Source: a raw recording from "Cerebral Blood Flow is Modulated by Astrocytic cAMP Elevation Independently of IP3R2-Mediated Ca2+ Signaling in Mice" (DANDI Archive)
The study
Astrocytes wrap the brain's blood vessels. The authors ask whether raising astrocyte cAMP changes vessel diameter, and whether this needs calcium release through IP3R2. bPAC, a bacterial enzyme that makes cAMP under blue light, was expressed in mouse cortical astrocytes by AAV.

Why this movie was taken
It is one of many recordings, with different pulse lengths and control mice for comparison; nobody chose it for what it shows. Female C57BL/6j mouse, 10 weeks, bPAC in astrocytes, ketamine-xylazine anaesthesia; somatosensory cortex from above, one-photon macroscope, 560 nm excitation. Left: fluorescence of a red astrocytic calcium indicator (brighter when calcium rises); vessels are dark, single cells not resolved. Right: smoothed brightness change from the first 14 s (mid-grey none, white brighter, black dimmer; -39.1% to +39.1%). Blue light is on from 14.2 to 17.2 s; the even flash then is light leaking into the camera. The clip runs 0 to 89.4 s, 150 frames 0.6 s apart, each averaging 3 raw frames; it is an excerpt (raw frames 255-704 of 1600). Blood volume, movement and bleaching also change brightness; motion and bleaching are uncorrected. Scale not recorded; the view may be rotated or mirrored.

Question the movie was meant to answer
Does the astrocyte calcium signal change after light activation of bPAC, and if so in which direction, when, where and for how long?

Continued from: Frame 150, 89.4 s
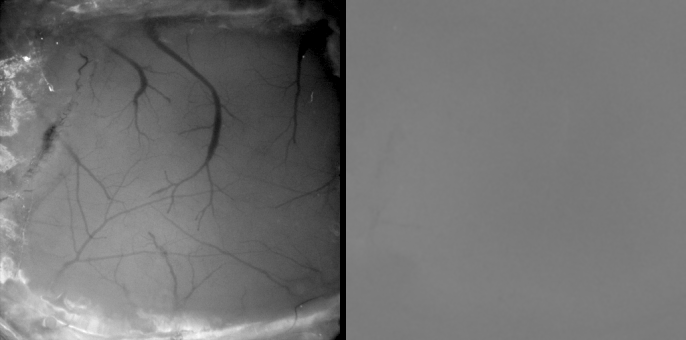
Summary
Astrocytes form a continuous sheet through the cortex and wrap its vessels, and their pooled indicator fluorescence reports calcium across the population. Until 13.8 s it was steady. Blue light from 14.2 to 17.2 s should have made bPAC produce cAMP. Leaked light added an even step of about 16% at 14.4 s. From 15.0 s a differently shaped signal grew on top of it, and in unsaturated cortex it peaked near 16.2 s at roughly 43% above baseline once the leak is subtracted.

After the light ended, fluorescence stayed high: about 33-37% on the brighter side of the cortex and 27% on the dimmer side at 18.6 s. It fell everywhere together, with a fast time constant of about 2 s, to roughly half the 18.6 s value by 21.0 s. A slower tail then drained from 9-10% at 29.4 s to 6-8% at 37.2 s and 2-3% at 67.8 s, reaching about baseline at 70-79 s and 1-2% below it at 89.4 s. Astrocytes clearing cAMP-driven calcium explain this best. No wave was visible once the flash had ended, and no measured vessel changed width.

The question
Largely answered. The astrocyte indicator signal rises after bPAC activation, beginning within about a second of the light and peaking before the light ends. It spans the whole window and is strongest on the side that is brighter at rest. The fast part fades by about 24 s and the tail lasts until at least 68 s. Its true end is uncertain, because comparison-group mice lose about 6% of their fluorescence by 89.4 s, probably to bleaching, so some elevation could remain hidden. The frames at 15.0, 15.6, 18.6, 21.0, 29.4 and 67.8 s show this, against flat frames at 11.4 and 13.8 s.

Two comparisons make calcium driven by bPAC likely. Comparison-group mice given 0.2 or 1 s of light show the flash and nothing after it. A 1 s pulse in this same animal gives a signal that keeps growing for about a second after the light. No comparison-group mouse with a 3 s pulse was examined, so a small indicator artefact is not excluded. The movie cannot test IP3R2.

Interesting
1. The signal peaks while the light is still on, and then decays in two phases, fast to about 24 s and slow to about a minute. A burst of calcium release that limits itself, followed by a smaller elevation sustained by lingering cAMP, would do this. I am confident of the peak and the two phases, less so of their causes. A cAMP sensor beside the calcium indicator, and a phosphodiesterase inhibitor to prolong cAMP, would test this.

2. The sheet falls in step, with no wave and a persistently weaker side. This could mean that each astrocyte responds to its own cAMP rather than to a spreading signal. The gradient may not be biological: the flash was nearly equal on both sides, the weaker side is also dimmer at rest, and the same side is weaker in other bPAC mice, so unlabelled background diluting the percentage change, or uneven illumination, could set it. Confidence is moderate, since blur hides single cells. Two-photon imaging and background subtraction would help.

3. Surface vessels keep their width despite the widespread astrocyte signal, although a 10% change would have been detectable. Any response may be smaller, or confined to deeper arterioles and capillaries. Confidence is moderate for the surface vessels and low for the rest. A plasma dye with line scans of diameter would test it.

